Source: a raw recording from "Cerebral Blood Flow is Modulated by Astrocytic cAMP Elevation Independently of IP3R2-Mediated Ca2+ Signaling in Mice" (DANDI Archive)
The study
Astrocytes wrap the brain's blood vessels. The authors ask whether a rise in astrocyte cAMP changes vessel diameter in mouse cortex, and whether that needs calcium release through IP3R2. Across the collection, a blue-light-activated cyclase (bPAC) raises astrocyte cAMP, and cAMP, calcium or labelled plasma is imaged; control mice, IP3R2 knockouts, startle and whisker stimulation serve as comparisons.

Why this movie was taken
It is one of several whisker-stimulation recordings (30 s, 1 min or 2 min), not chosen for what it shows. A male C57BL/6J mouse, about 20 weeks, received 30 s of whisker stimulation; its start time is not stored. Whether the mouse was awake is not stated. Somatosensory cortex is seen from above by one-photon macroscope (560 nm excitation, 5 Hz). Astrocytes express Pink Flamindo, brighter as cAMP rises; vessels are dark, single cells are not resolved. Left: fluorescence, fixed contrast. Right: smoothed change from the first 40 s, slow trend removed per pixel (mid-grey none, white +2%, black -2%). 160 frames cover 0 to 636 s, 4 s apart, each averaging 10 of every 20 raw frames. Blood volume, movement and bleaching also alter brightness; motion is uncorrected. Scale not recorded; the picture may be rotated or mirrored.

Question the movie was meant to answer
Does the astrocyte cAMP signal in somatosensory cortex change during a recording with whisker stimulation, and if so when, where and in which direction?

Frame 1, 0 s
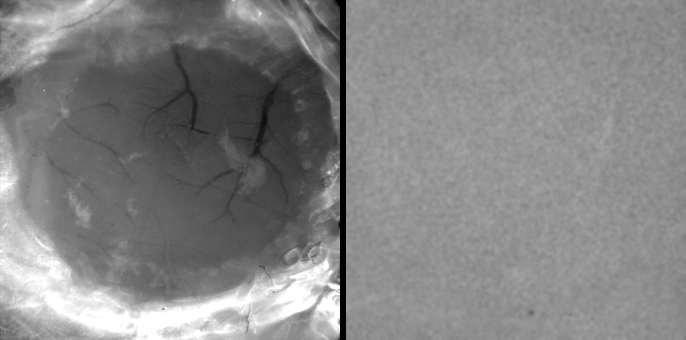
Astrocytes fill this patch of somatosensory cortex, and their endfeet wrap its vessels, placing them between active neurons and the blood supply. Their cAMP is set by cyclases that make it and phosphodiesterases that break it down. In other work, noradrenaline acting on astrocyte β-adrenergic receptors is a strong way to raise it, so arousal could drive a widespread rise. Whisker input instead reaches the barrel field through the thalamus, mainly in the opposite hemisphere, and could act more locally. The experiment asks which, if either, Pink Flamindo reports.

Blood complicates the answer. Active cortex normally receives more blood, and haemoglobin absorbs strongly near 560 nm, so hyperaemia would dim the sensor signal even with steady cAMP. Surface vessels already show this absorption as dark branching trees; their form alone does not securely separate arteries from veins. The bright rim is probably bone and tissue around the window, not astrocyte signal.

The cortex is in its reference state, and no coherent patch stands out. This first frame nevertheless sits about 0.3% above the 40 s baseline, with cortex and rim raised together. A change shared by bone and cortex is probably illumination or an imperfect trend correction rather than cAMP, and it sets a scale: whole-field shifts of 0.3% occur here without any known stimulus. A faint pale streak near the large vessel trunk probably reflects slight movement or a calibre change.

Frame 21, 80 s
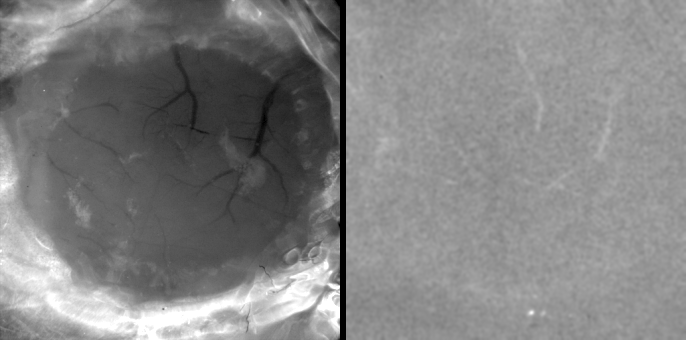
The cortical vessels now respond, probably to the whiskers. The large surface vessels pale abruptly at 68 s, the thick trunk by about 0.25% relative to nearby tissue; by 80 s the neighbouring vessel tree has joined. A weaker trace at 48 to 52 s shows that vessel tone also wanders unprompted. The stimulus time is not stored, but in five other recordings from this whisker series the large vessels pale within the same few seconds, which points to stimulation beginning at about 60 to 68 s.

Two vascular changes could do this. The vessels may narrow and hold less blood: in awake mice, large cortical draining veins lose haemoglobin within seconds of locomotion onset (PMC11931294). Alternatively, if they are veins, functional hyperaemia may fill them with better-oxygenated blood, because deoxygenated haemoglobin absorbs 560 nm light more strongly than oxygenated. The picture is steady to a few hundredths of a pixel and the lines follow vessels in several directions, so sideways movement is unlikely. Raised cAMP confined to endfeet would also outline vessels, but such an abrupt onset favours blood.

Between the vessels, cortex brightens from about baseline at 60 to 64 s to 0.3 to 0.4% above it at 80 s. The rim gains nearly as much, so most of this is not specific to astrocytes. A small, early cAMP contribution cannot be excluded. No sharply bounded barrel-field patch is clear yet.

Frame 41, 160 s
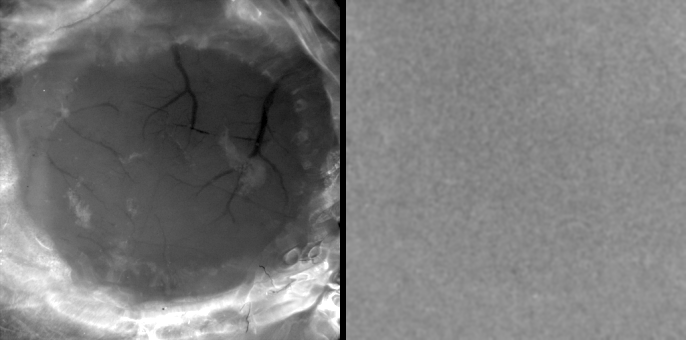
The vascular response ends and reverses, as expected when a 30 s whisker stimulus stops. The pale traces on the large vessels peak at 80 to 84 s, fade through 92 s, and give way by 104 s to faint dark ones, deepest at 108 s and gone by about 150 s. In other recordings of this series the matching pattern lasts about 30 s after 30 s of stimulation, about 1 min after 1 min and about 2 min after 2 min. Duration following the stimulus makes a spontaneous swing in tone unlikely. The dark phase could be slow venous widening or a return of deoxygenated blood; brightness cannot separate them.

During the response, cortex on the side away from the thick trunk brightens slightly less than the cortex flanking it, by about 0.05% at 80 to 100 s. This weak, soft-edged deficit is near the noise, but a dim patch lies in an overlapping place in another recording from the same animal, and stronger ones occur in another mouse. More blood in small vessels of active barrel cortex would explain it.

The broad brightening holds at 0.3 to 0.4% to 96 s and is lost within the next 8 s. Cortex falls more than the rim and remains relatively dim, most clearly at 132 s, when central cortex is about 0.1% below baseline and the lower rim 0.1% above it. More blood in unresolved vessels is the simplest cause of that difference; a small fall in astrocyte cAMP cannot be excluded. A cAMP rise lasting 30 s should decay slowly: in other work, responses to 30 s of noradrenergic stimulation lasted about 38 s (PMC6981284). No sustained cAMP rise is evident.

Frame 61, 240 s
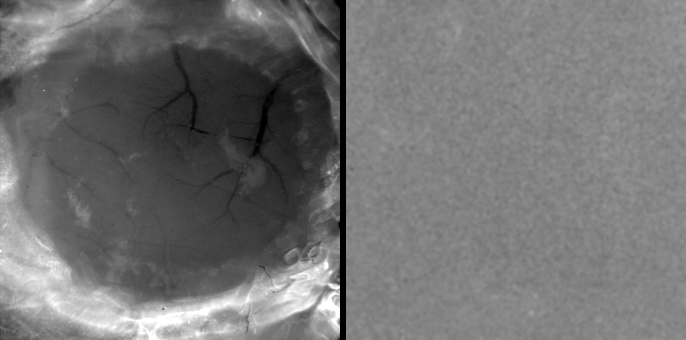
Astrocytes show no distinct cAMP response as the field brightens, drops and steadies. Pink Flamindo brightness sits about 0.2 to 0.3% above baseline through 196 s, falls by about 0.2% within the next 4 s, is lowest at 212 s and is nearly back by 240 s. The rim makes the same fall at the same moment, so most of it is not a change in cortical cAMP or blood; illumination or gain explains it more simply.

A smaller part belongs to cortex. At 212 s central cortex is about 0.2% below baseline while the rim is near it, a broad difference without a sharp border. Haemoglobin in unresolved small vessels could account for it, as could a slight fall in cAMP. The large surface vessels leave no clear trace, so their calibre and blood content probably changed little.

This dip begins about 100 s after the vessels' response ended. It is therefore less likely to be a direct effect of the whiskers, and it makes slow spontaneous fluctuation in cortical blood plausible. No local barrel-field patch or sustained widespread cAMP rise appears here.

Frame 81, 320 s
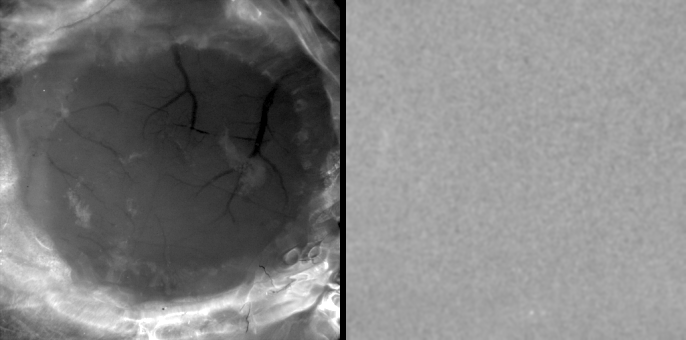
Astrocytes give no convincing cAMP response here, even though the whole field brightens by 320 s. Between 252 and 308 s the signal stays slightly below baseline with small wavering, and the large vessels pale only faintly and briefly near 300 s. Brightness then jumps by about half a percent within one 4 s step, from 308 to 312 s, and creeps to nearly 0.6% above baseline at 320 s. In other work astrocyte cAMP took about 33 s to peak under sustained noradrenergic drive (PMC6981284), so this onset is too abrupt.

A noradrenaline-driven cAMP rise could be widespread, but it should be strongest in sensor-expressing cortex. Instead the bone and tissue rim brightens as much as the cortex, with no step at the window edge and no barrel-field patch. A change in excitation light or camera gain explains that uniformity best, although cortical light scattered over the rim could hide a small astrocyte contribution. Other recordings in this series also contain abrupt whole-field steps late in the record.

The large surface vessels leave no clear trace during the jump, unlike at 68 s, so it gives little sign of constriction or blood loss. Whether the brightness persists will help separate a passing step from a slower cAMP rise.

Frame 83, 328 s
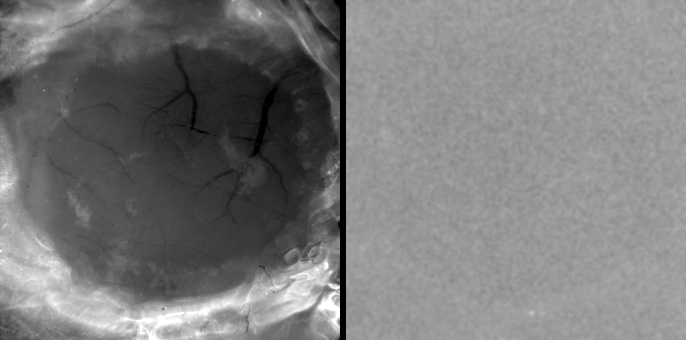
Astrocytes still show no distinct cAMP response: the field-wide brightening is already fading, with part of the gain lost through 324 and 328 s, though the signal is still about 0.4% above baseline. In other work, astrocyte cAMP builds and decays over tens of seconds (PMC6981284), so a rise made mostly within one 4 s step that starts to reverse within 8 s of its peak fits a passing change in illumination or gain better than a sustained noradrenaline-driven rise. Eight seconds is too short to settle that.

The fading is not perfectly even. Central and upper cortex end slightly darker than the lower margin and the rim, a difference of about 0.1% and close to the noise. If real, it could mean a little more haemoglobin in unresolved small vessels or a slight fall in cAMP, neither of which a pure lamp change would confine to cortex. The large surface vessels leave no clear trace, so their calibre probably changed little, and no barrel-field patch appears.

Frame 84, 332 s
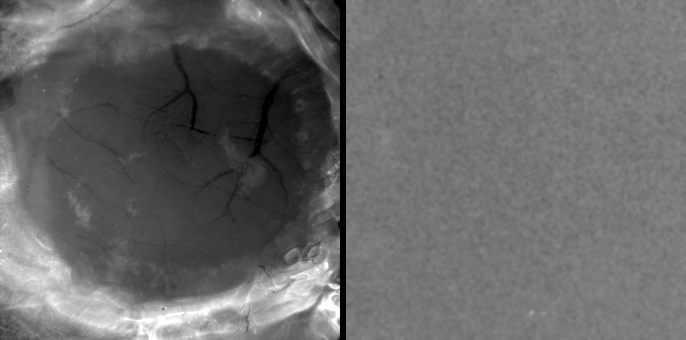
Astrocytes again give no sign of a cAMP response: the field-wide brightening ends within one 4 s step, as Pink Flamindo brightness falls by roughly half a percent to just below baseline. The whole excursion since 308 s lasted less than about 24 s. If a widespread noradrenaline-driven cAMP rise had caused it, phosphodiesterases would have to clear the cAMP; in other work, responses to 30 s of noradrenergic stimulation lasted about 38 s, set by the cells' cAMP rather than by the sensor, which can respond within seconds (PMC6981284).

Blood flow can change this fast, but added haemoglobin should dim cortex and outline its vessels. Here the bone and tissue rim dims about as much as the cortex, and no clear vessel trace or barrel-field patch appears. A passing change in illumination or gain therefore remains the best explanation, though scattered cortical light could still hide a small tissue component. The slight unevenness I raised at 328 s now carries little weight, because this larger fall is nearly uniform.

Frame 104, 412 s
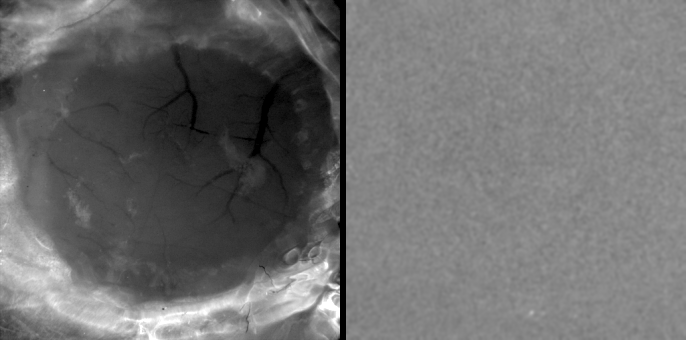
Astrocytes still show no cAMP response that stands out from whole-field fluctuation. The signal recovers to baseline by 336 s, then flickers between about 0.2% below and 0.2% above it, with brief dips at 356 and 372 s. From 384 s it settles about 0.15% above baseline through 412 s. This plateau lasts longer than the earlier brightening, so a weak, widespread cAMP rise cannot be dismissed on timing alone. However, the bone and tissue rim brightens as much as cortex, and neither a barrel-field patch nor a clear large-vessel trace appears, so another illumination or gain shift remains likelier.

The one local event lies near the window margin farthest from the thick trunk. A faint pale patch at 344 s gives way to a small dark spot, just visible at 360 s and strongest from 372 to 380 s, when it is about 0.35% darker than its surroundings and grows a short tail pointing inward. It shrinks to a point at 384 s and is gone by 388 s. A spot this compact and reversible could be local blood pooling in a small vessel, a passing absorber, or shifting material under the window. A focal fall in astrocyte cAMP is possible but less likely, and a whisker-driven response should cover more cortex.

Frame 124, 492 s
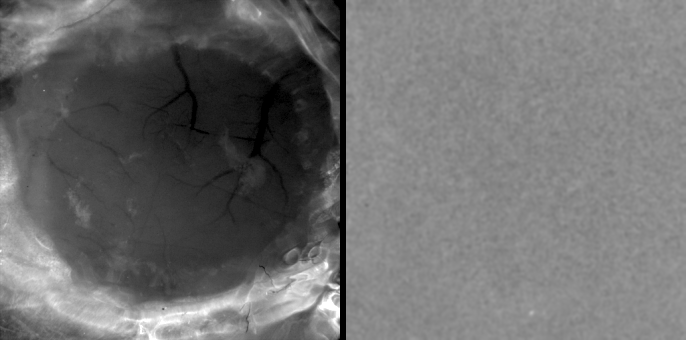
The large surface vessels pale again, weakly, from 424 to 432 s, on both the thick trunk and the neighbouring tree, and lose the trace by 436 s. The change is about half the size of the one at 80 s and follows no known stimulus, so vessel tone or blood oxygenation evidently fluctuates on its own. A small focus shift cannot be excluded.

Astrocytes still give no sustained cAMP response. Pink Flamindo brightness slips slightly below baseline at 440 s, rises to about 0.25% above it at 452 s, and then flickers, with separate single-frame peaks of nearly half a percent at 472 and 480 s. Each peak is largely lost within 4 s, far too quick for cAMP clearance, so fluctuating illumination or gain is likeliest. The 440 s dip looks deeper over central cortex, and the lower rim brightens less at 480 s, so a small blood-volume contribution is possible. No barrel-field patch appears.

Near the window margin farthest from the trunk, a compact dark spot returns at 460 to 468 s, with a faint tail pointing inward toward thin surface vessels, and is gone by 476 s. It lies in the same place as the earlier spot. Such recurrence favours a fixed structure, perhaps a small vessel changing its blood content or tissue shifting slightly, over a passing absorber. A focal cAMP fall seems less likely.

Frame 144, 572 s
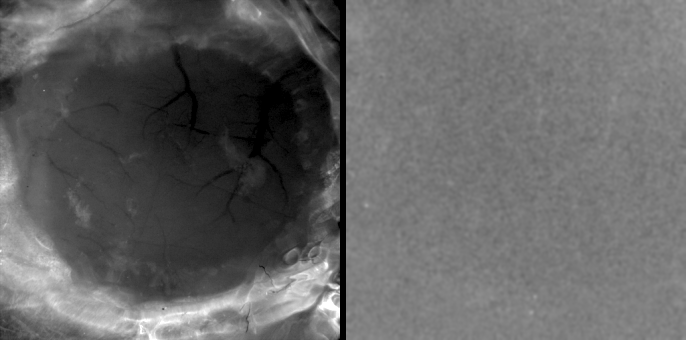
Astrocytes still give no sustained cAMP response. Pink Flamindo brightness wavers a little above baseline, with two isolated single-frame flashes of about 0.4% at 504 and 520 s, each gone by the next frame 4 s later, and then drifts to about 0.1% below baseline at 572 s. Flashes this brief cannot be cAMP building and clearing; illumination or gain is the main suspect. However, the lower rim brightens less at 520 s, and central cortex is about 0.15% lower than the lower margin at 572 s, so a small cortical contribution from blood volume or cAMP is possible.

The large surface vessels reappear as faint pale lines at 532 s and, more weakly, 572 s, when the tissue around them is dim. Slight narrowing or better-oxygenated blood could cause this, but so could a small focus shift, or dark vessels simply sharing less of the surrounding fall. A pinpoint near the rim farthest from the trunk also turns from dark to pale by 532 s, which favours slight movement. No barrel-field patch appears.

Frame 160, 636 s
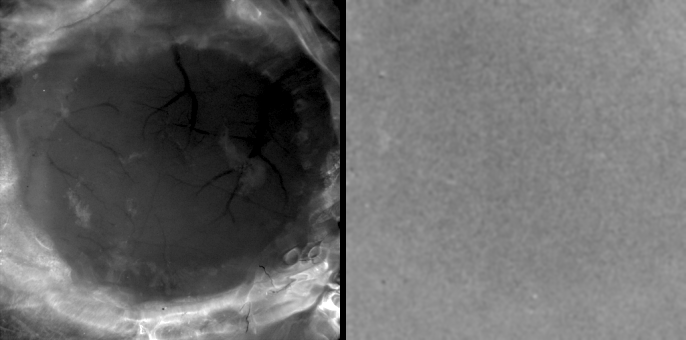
Astrocytes end the recording without a cAMP response that can be separated from whole-field fluctuation. Pink Flamindo brightness sags further below baseline, to about 0.3% at 600 s over central and upper cortex, jumps by nearly 0.4% between 604 and 608 s, then slips back by 616 to 620 s. Central cortex ends at baseline at 636 s. The rim takes part in the jump and ends about 0.2% higher than central cortex, the reverse of what a cAMP rise in sensor-expressing tissue should give, so illumination or gain is likeliest for the jump. A little extra blood, or slightly lower cAMP, could hold central cortex back; an imperfect trend correction near the end could too.

The large vessels pale weakly at 580 to 584 s, and a short dark trace marks the upper part of the tree next to the thick trunk at 624 s, gone by 636 s. That fits a small swing in vessel tone, though movement or focus could mimic it.

Overall, the clearest biological event is the vascular one at 68 to 96 s, which is probably whisker-evoked because the other recordings in this series respond at the same time. No cAMP rise can be separated from it. Small or slow cAMP changes could be hidden by the fluctuations or by detrending.

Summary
Astrocytes sit between active neurons and blood vessels, and their cAMP reflects cyclase production against phosphodiesterase breakdown. Pink Flamindo reports that balance, but haemoglobin, movement and light level also alter its brightness. The clearest event is vascular: the large surface vessels paled abruptly at 68 s, by about 0.25% against nearby tissue, faded by 96 s, turned slightly dark near 108 s and recovered by about 150 s. The same onset, to within a few seconds, occurs in five other recordings of this whisker series, and the response lasts longer after longer stimulation, so it was probably whisker-evoked. Narrowing, or better-oxygenated venous blood, could cause it. The field brightened by 0.3 to 0.4% at the same time, but so did the bone and tissue rim. Weaker vessel traces came at 424 to 432, 532 and 580 to 584 s. An abrupt whole-field brightening of over half a percent lasted from 312 to 328 s, and one-frame flashes came at 472, 480, 504 and 520 s; illumination or gain explains these best. Beneath all this, raw brightness fell slowly throughout. No distinct astrocyte cAMP response emerged.

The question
This movie answers only partly. The signal does change, most clearly at 68 to 96 s: vessels and most of the field become paler, cortex away from the thick trunk perhaps slightly less so. The sharp onset and the vessel pattern point to blood, and the rim's brightening shows that most of the rest is not specific to sensor-expressing cortex. There is no sustained, cortex-restricted rise that could be assigned to astrocyte cAMP. In other work, cAMP needed more than a few seconds of noradrenergic drive and took about 33 s to peak (PMC6981284), so 30 s of whisker input may raise it little. Stimulus time is inferred from the other recordings, at about 60 to 68 s, not stored. Responses of a few tenths of a percent could be hidden by whole-field fluctuation, and a slow change by detrending, so absence is not proven.

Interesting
First, large vessels become paler, not darker, during probable whisker stimulation. I am fairly confident that this is haemodynamic and stimulus-locked, but not whether calibre or oxygenation changed. In awake mice, draining veins lose haemoglobin at locomotion onset (PMC11931294), so arousal or movement could contribute. Imaging at a second wavelength, or labelled plasma with pupil and movement tracking, would decide.

Second, the whole field brightens by 0.3 to 0.4% with the vessel response and drops within 8 s as it ends. Similar brightening accompanies the vessel response in the other recordings. It could be a true tissue signal scattered over the rim, or light or movement from the stimulator, and whole-field steps of equal size occur at other times. Sham stimulation and a cAMP-insensitive red fluorophore would separate these.

Third, raw brightness falls about 14% in central cortex and 15 to 20% in the rim from 0 to 636 s; the near-black cortex around the thick trunk is partly the display floor. Because the rim falls at least as much, bleaching or lamp drift is likelier than falling basal cAMP.

Fourth, a compact dark spot near the window margin farthest from the trunk appeared at 364 to 384 s and again at 460 to 468 s. It may be a small vessel intermittently filling with blood, or shifting tissue. My confidence in a vascular origin is low; registered, higher-magnification imaging with labelled plasma would decide.

